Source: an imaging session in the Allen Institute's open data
# A motor cortex neuron that earns water from the first trial, while cue responses around it fade

When a mouse is paid in water for the activity of one cortical neuron, that neuron usually becomes more active and the rewards come faster. This session ran the other way. The chosen neuron won each of its first eight trials within a few seconds. Ten minutes later it still earned water on most trials, but answered fewer than half the cues promptly. A neighbouring cell that had answered the start of trials, whether or not the chosen neuron did, stopped answering at about the same time.

Beneath this ran a slow wave, about one every 1.6 seconds, shared by every recorded site. It rolled on through failed trials and subsided when water came. The session says little about learning. It shows how a patch of motor cortex moves between idling and acting, and how the rewarded neuron's company changes with the occasion.

## The circuit and the task

The cells are excitatory neurons 125 µm deep in primary motor cortex, in upper layer 2/3, of a six-month-old female mouse. They carry the slow calcium indicator GCaMP6s. Neurons in this layer excite one another and receive input from sensory cortex and thalamus, so their firing can reflect both an action and its sensory consequences. Neighbours here share a field 0.8 mm across.

One cell, the conditioned neuron, controlled a motorised water spout. The spout withdrew at the start of a trial, and a sound followed 0.18 s later. Together these form the cue. Fluorescence above a threshold then drove the spout towards the mouth, with a delay of roughly 0.1 s. If it covered 6 mm within 10 s, a lick released water. The rig commanded a blue light after every trial, and a new trial could begin only after the neuron had been quiet for half a second. The mouse earned water on 79 of 96 completed trials in about 18 minutes. Rest was recorded before and afterwards. The amount of earlier training is unknown.

The experimenter picked 27 sites, two of which overlap. Seventeen showed clear calcium transients and are the cells described here. The nine other distinct sites showed few or none. Their average serves as the background, a signal that probably comes mostly from surrounding axons and dendrites. Activity is given as a percentage of baseline fluorescence, with that background subtracted except for the suppressed cell described below. A burst is a rise of the conditioned neuron from near baseline to more than 80%. The image faded badly near the end, so the numbers refer to the first 83 trials unless stated.

## 1. Control was present at once and then weakened

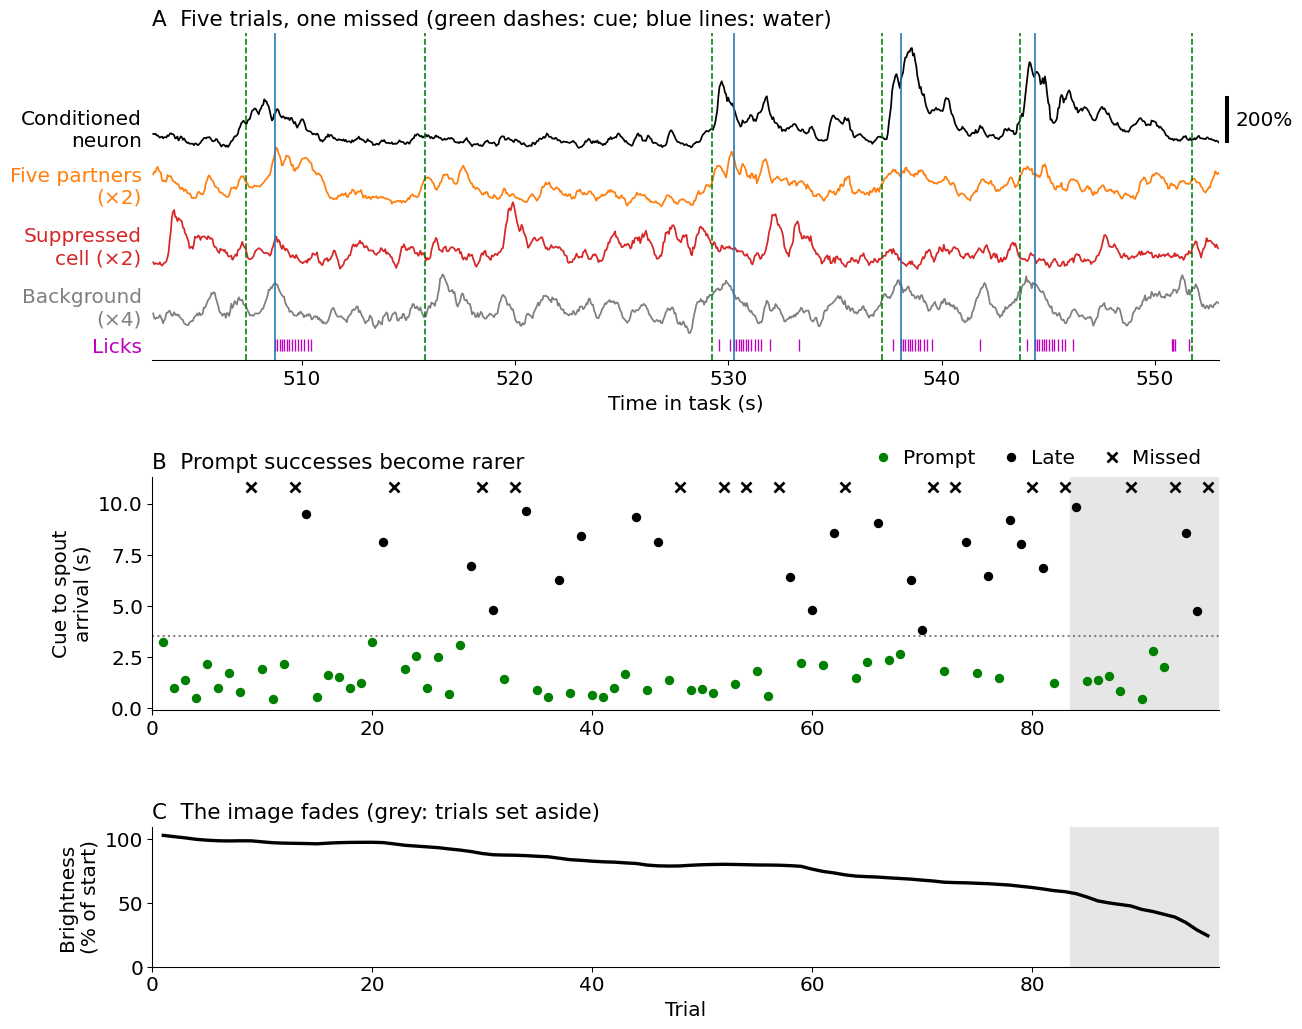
The conditioned neuron burst 3.6 times a minute at rest before the task, 6.6 times a minute during it and 2.5 times a minute afterwards. A burst in a trial typically brought water one second later (panel A). The spout arrived within 3.5 s of the cue, a prompt success, on 59% of trials. The neuron's earlier resting activity, run through the same rule, would have managed this 17% of the time. Its task activity would have managed 33% had trials begun at arbitrary quiet moments, or 40% had they begun just after it fell quiet. The neuron was thus both more active in the task and timed to the trials.

It made no lasting gain. Its activity in the second before water showed no trend over the first 40 trials (rank correlation 0.01). Prompt successes fell from 23 of 28 trials in the first third to 16 of 28 in the second and 10 of 27 in the last (panel B). They were quickest in the middle third, with medians of 1.5, 0.9 and 1.9 s. Bursts fell from 8.2 to 6.6 to 5.2 a minute. Late successes made up most of the loss, so rewards slipped only from 25 to 23 to 21.

Part of this could have been optical. The field dimmed to about 57% of its starting brightness by trial 83, and to about a quarter by the end (panel C). It recovered to three quarters after a break, as expected if water under the lens had been lost and replaced. Dimming made the task harder, even though the threshold was lowered by a fifth around trial 71. Yet restoring the lost brightness and applying the original threshold raises the last third only from 10 prompt successes to 12. Most of the decline came from bursts that did not happen. It was not irreversible, because 7 of the final 13 trials were prompt again.

In a larger study of this task, conditioned neurons were chosen for weak responses to trial start and roughly doubled their activity within 40 trials (Daie and colleagues, 2026, a preprint). This neuron may already have received input tied to the trial routine, leaving little to learn.

## 2. The neuron fired near the cue or not for several seconds

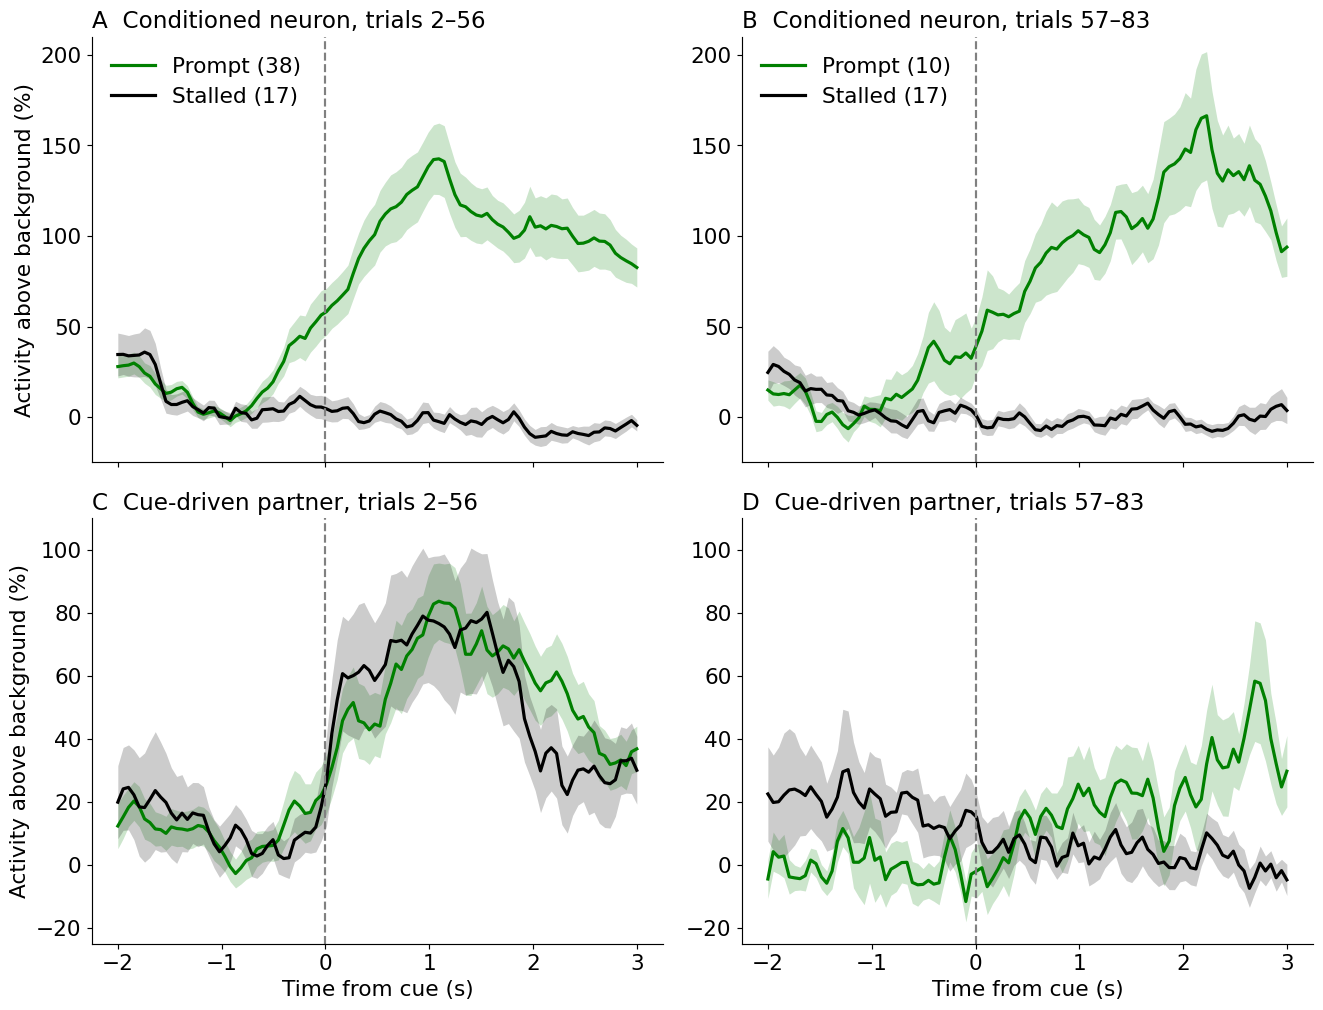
Trials fell into two groups. Forty-nine were prompt, with a median of 1.3 s from cue to arrival. The other 34 stalled: 20 succeeded late, at a median of 8.1 s, and 14 were missed. Only three arrivals fell between 3.5 and 6 s. A first burst began at a rate of 0.32 per second around the cue, 0.08 per second from 1.5 to 5 s, and 0.15 per second thereafter. Stalled trials by definition lacked a large response, but they held no weakened one either. The neuron's average stayed flat (panels A and B; shading is standard error).

On prompt trials the average began climbing before the cue. In 13 of the 82 trials with a preceding interval, a burst started before the spout had even withdrawn. All 13 were prompt, against 35 of the remaining 69. None of the other 16 cells convincingly predicted the outcome at that moment.

This looks like anticipation, and the mouse could have timed it, since the cue always came about 0.75 s after the required quiet period. But the rule itself offers a duller account. It starts trials during lulls, and a neuron that has just fallen quiet tends to fire again. Early bursts occurred on 16% of trials. That exceeds the 6% seen after arbitrary quiet moments, but not clearly the 11% seen just after the neuron had fallen quiet (p = 0.09). The head start is real, while its status as preparation is unproven.

## 3. A neighbour answered the cue even on stalled trials, and then stopped

Five other cells rose above the background around the time of water, more than at shuffled times. I call them partners. The strongest also responded to the cue (panel C above). It rose within about 0.1 s of the sound, though the spout's withdrawal could equally be the trigger.

Through trial 56, this cell answered on stalled trials as well as prompt ones. On the 17 stalled trials its activity rose by 61% in the first second, and it responded clearly on 11 of them, where chance would give about three. News of the trial had therefore reached this patch of cortex without recruiting the conditioned neuron.

Then the response, already waning, all but vanished (panel D). The cell had answered 28 of 55 cues, and it answered only 2 of the next 27. On the 17 later stalled trials it never answered (p = 0.002 for the change in response size). A second partner's average cue response fell from 27% to 3%. Neither cell had simply drifted out of view. The first weakened generally but still reached 71% around late rewards, down from 134%. The second was as active around water in the last third as in the first, at 52% against 44%.

One cell went the opposite way. It was active for 2%, 8% and 19% of the time across the three thirds. From trial 35 onward it was active after the cue on 10 of 24 stalled trials but only 2 of 25 prompt ones. I noticed this cell after the fact, so it is only a lead.

The strongest partner's cue response was not needed for success: 8 of the 10 prompt trials in the last third lacked it. Its loss accompanied the stalls but need not have caused them. My guess is that it reflects an orienting movement or an alerting input that waned as thirst eased. Drinking bouts did shorten slightly, from about 1.4 to 1.3 s. Habituation to the cue would fit as well.

## 4. Bursts that began alike kept different company

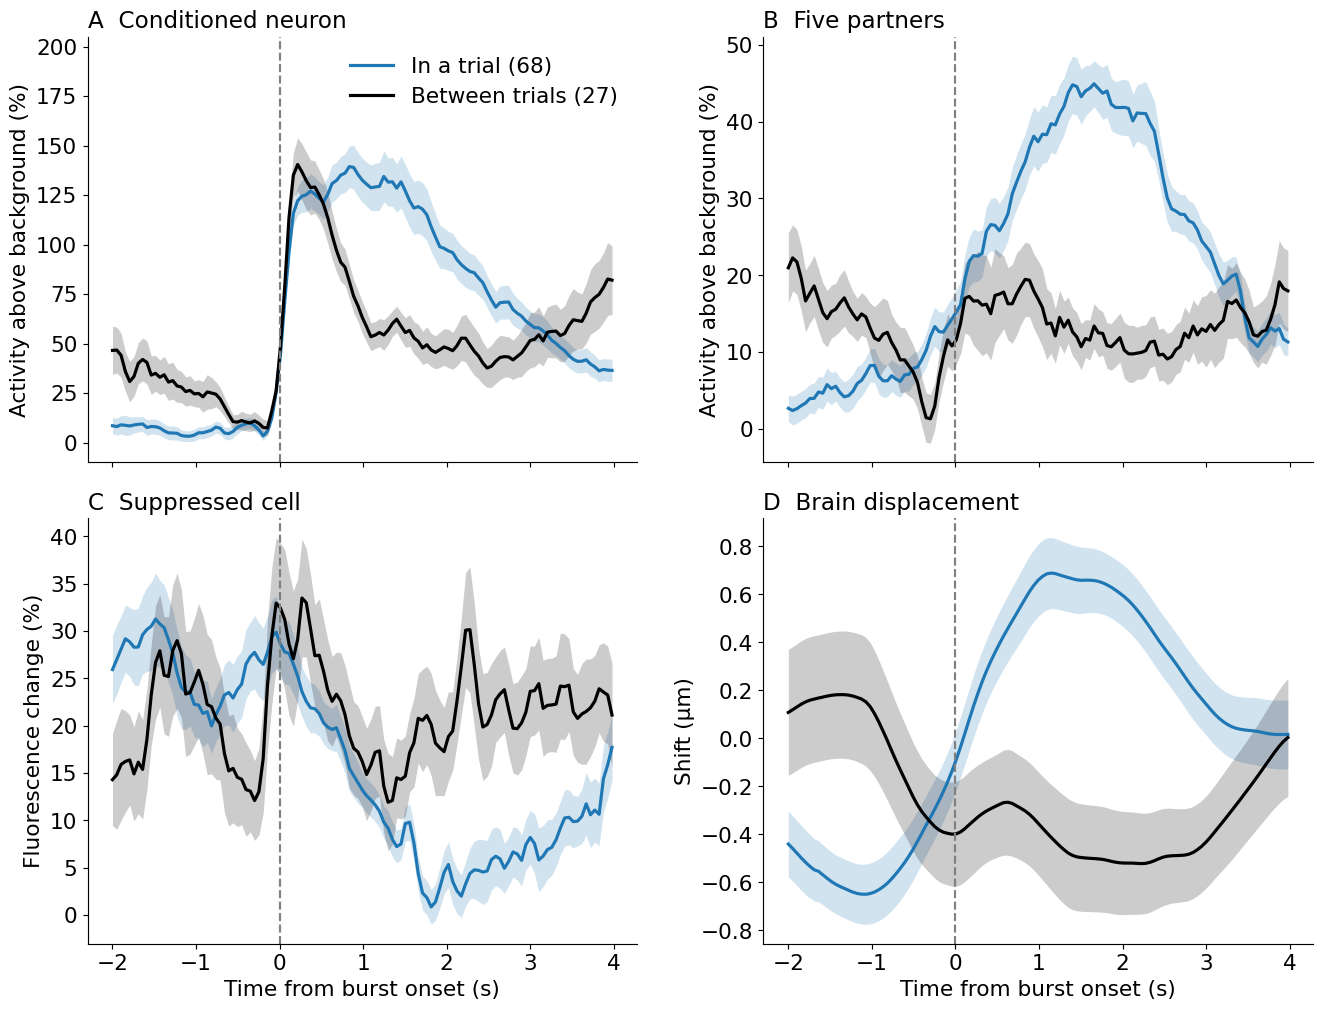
The conditioned neuron also burst between trials, when it could gain nothing, typically about five seconds after water. Those 27 bursts began as strongly as the 68 that occurred in a trial or just ahead of its cue, reaching 132% against 120% in the first half second. But bursts in trials lasted longer, standing about twice as high one to two seconds after onset (panel A).

In a trial, the five partners rose by 34%. Between trials they changed by −1%, or about 8% measured from the dip just before the burst (panel B). Burst size does not explain the contrast. The smaller half of the bursts in trials, no larger overall than those between trials, still brought a rise of 33%. The contrast also held when partners were chosen on half of the in-trial bursts and measured on the rest. It did not depend on the cue, since the 17 bursts that came more than 3.5 s into a trial brought a partner rise of 44%. The partners reached half their peak about 0.3 s after the conditioned neuron and peaked about 1.7 s after its onset, when the mouse was usually drinking. They stayed flat after the few in-trial bursts that brought no water, and rose by an unreliable 6% during the 29 bursts at rest.

Neither kind of burst was solitary. The background jumped by about 17% at the start of both, but stayed up mainly in trials, by 11% against 3% one to two seconds later. Above that background, the 16 other cells rose by 7% on average in both cases, because different cells took part. One cell rose by 23% after bursts between trials and fell by 12% after bursts in trials. The pattern across cells separated the two kinds in held-out bursts with a score of 0.91, where 0.5 is chance and 1 is perfect.

Bursts in trials also came with a brain shift of about 1.2 µm, a sign of movement, and bursts between trials did not show that shift (panel D). Displacement is unlikely to have produced the bursts themselves. They occurred without it, and a shift of about 10 µm during later rest left the neuron no brighter.

A burst alone therefore does not recruit the partners strongly. They join when it leads to water. Perhaps the burst moves the spout, the mouse senses the approach and acts, and the partners report that sensation or action. The interface would then create a correlation between neighbours through the outside world. Equally, bursts in trials may belong to a deliberate movement that recruits the partners slightly later. Moving the spout without a burst would separate the two.

## 5. A slow wave occupied the circuit while it waited

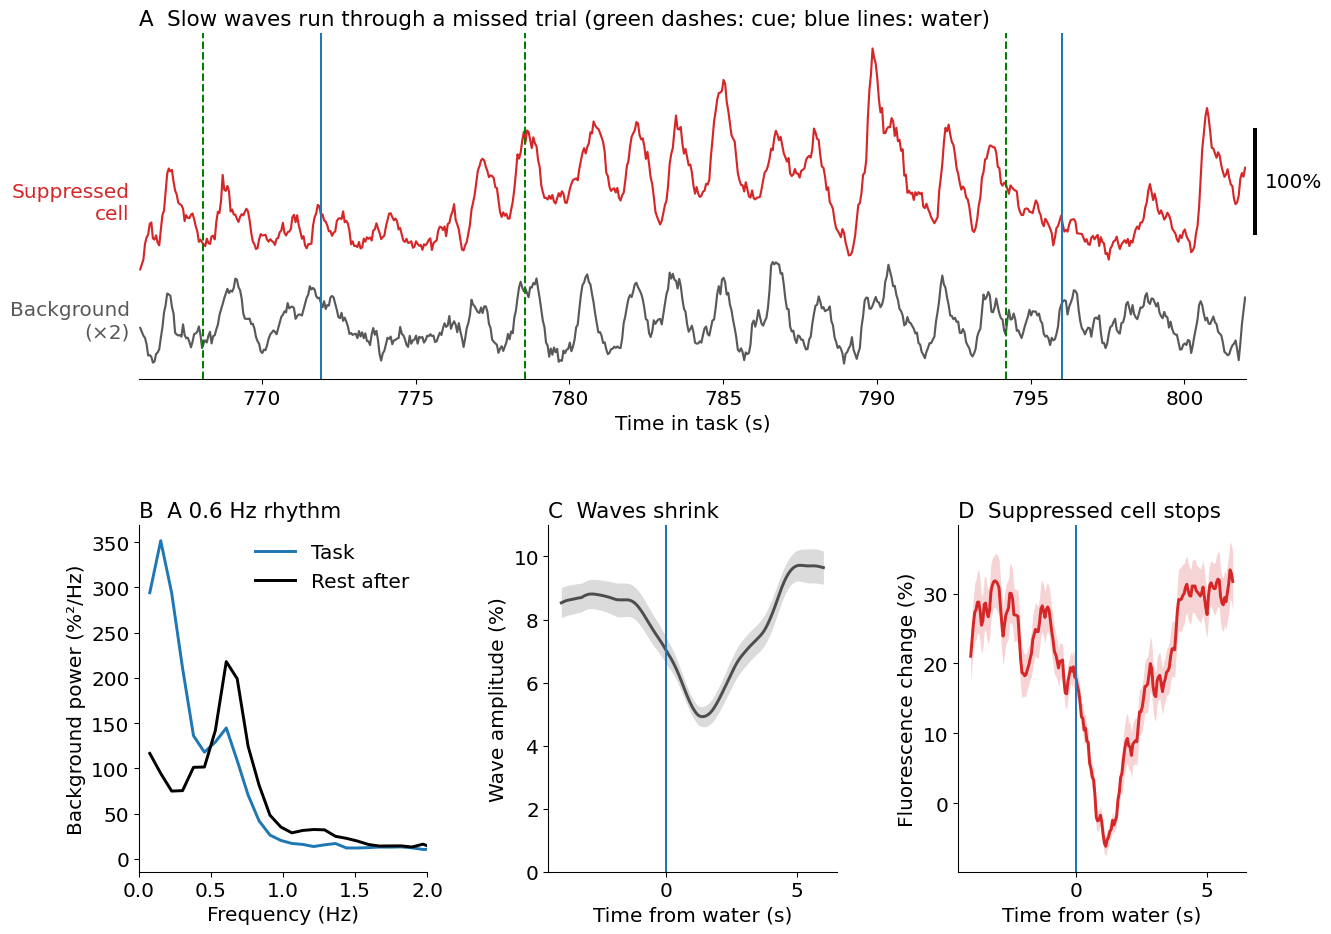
The background rose and fell at about 0.6 Hz, both in the task and at rest (panels A and B). In the rest period after the task, a typical wave measured 27% of baseline fluorescence from trough to crest and lasted 0.6 s at half height. All the sites rose together, to within about 0.1 s.

The waves depended on what the animal was doing. One to two seconds after water, their amplitude about the mean fell to 5.1%, against 8.3% at shuffled times. None of 500 shuffles came as low. They had recovered by five seconds (panel C). From one to three seconds after the cue, amplitude was 10.0% on stalled trials and 6.4% on prompt ones. During the half minute of rest in which the brain was most displaced, presumably by movement, it was 4.6% against 11.0% afterwards, although one briefer displacement left the waves intact.

The waves do not seem to cause the stalls. Their amplitude before the cue did not predict the outcome (score 0.53 on the same scale as above). It grew only slightly across the session, from 7.8% to 8.8%. Large waves mark a trial in which water has not come, without forecasting one.

Rodent cortex is known to show large, slow, shared fluctuations in quiet wakefulness. They give way to smaller and faster ones during movement, under the influence of thalamic and cholinergic input (reviewed by Poulet and Crochet, 2019). These waves are probably that idling state, although their frequency also matches the slow oscillation of sleep. Their quick rise, slower fall and shared timing favour a neural origin over a scanning or pulse artefact. Some related indicator lines show widespread epileptiform events (Steinmetz and colleagues, 2017), and without an electrical recording I cannot exclude an abnormal contribution.

## 6. One cell rode the waves and fell silent with water

One cell followed the slow waves at 1.4 to 1.7 times the size of the background swing. In the missed trial in panel A it rises on crest after crest. The conditioned neuron and several partners swung about as far. But this was the only cell whose raw fluorescence clearly fell around reward, when nearly every other site brightened.

Its signal dropped from a session average of 22% to 1% between 0.3 and 1.3 s after water (panel D). It was below its average on 67 of 69 rewards, and fell nearly as far when the brain moved least. Large transients, above 60%, occupied 12% of other times and less than 1% of that window. Bursts of the conditioned neuron between trials brought no such sustained fall (panel C of the previous figure). Its silence therefore goes with collecting water, not with the conditioned neuron's firing.

This cell seems to belong to the idling state. It may lose its drive when the waves subside, or be inhibited by interneurons recruited during licking. No inhibitory cells were recorded.

Many cells took little part in success. Besides the conditioned neuron, five partners and this cell, seven did not clearly differ from the background around water, and three rose less than it did. One of the seven became active 1.5 to 3 s after water, about when licking ended. Before background subtraction, even the nine nearly silent sites brightened by 13 to 25% around water. Most of what looks like a field-wide reward response is this shared signal.

## 7. The background rose after a failed trial expired

The blue light was commanded for 1 to 4 s, starting 2.2 s after water or immediately at the time limit. It was probably a masking flash used as a control for optical stimulation, although its delivery and target are not documented.

After rewards, the background barely responded, rising by 1%. After the 14 misses it rose by 15% between one and two seconds after the light command (p = 0.004 for the difference). Part of that is a rebound, because misses tend to end in a lull. Still, the background reached 24%, against 18% at comparable moments within stalled trials (p = 0.02). The cells did not clearly rise beyond it. The conditioned neuron burst within 2.5 s on four occasions, close to the three expected by chance. The length of the light had no relation to the speed of the next trial.

Light leaking into the microscope would have appeared at once and after both outcomes. My guess is that the signal mildly alerted an idle animal, while meaning little to one that had just drunk. On misses, however, the light cannot be separated from the expiry of the trial.

## What this adds up to

In this mouse, a rewarded trial could hold three separable events: a cue signal in some neighbours, a burst in the conditioned neuron, and a later change of state in which partners fired, waves shrank and one cell fell silent. The cue signal and the burst could each occur without the other, and the burst without the change of state. As the session went on, cue responses faded while activity around reward largely survived.

These are observations on 17 hand-picked cells in one animal, with licks and brain motion as the only measures of movement. The dissociations were measured. The roles of thirst, sensory feedback and inhibition remain conjecture.

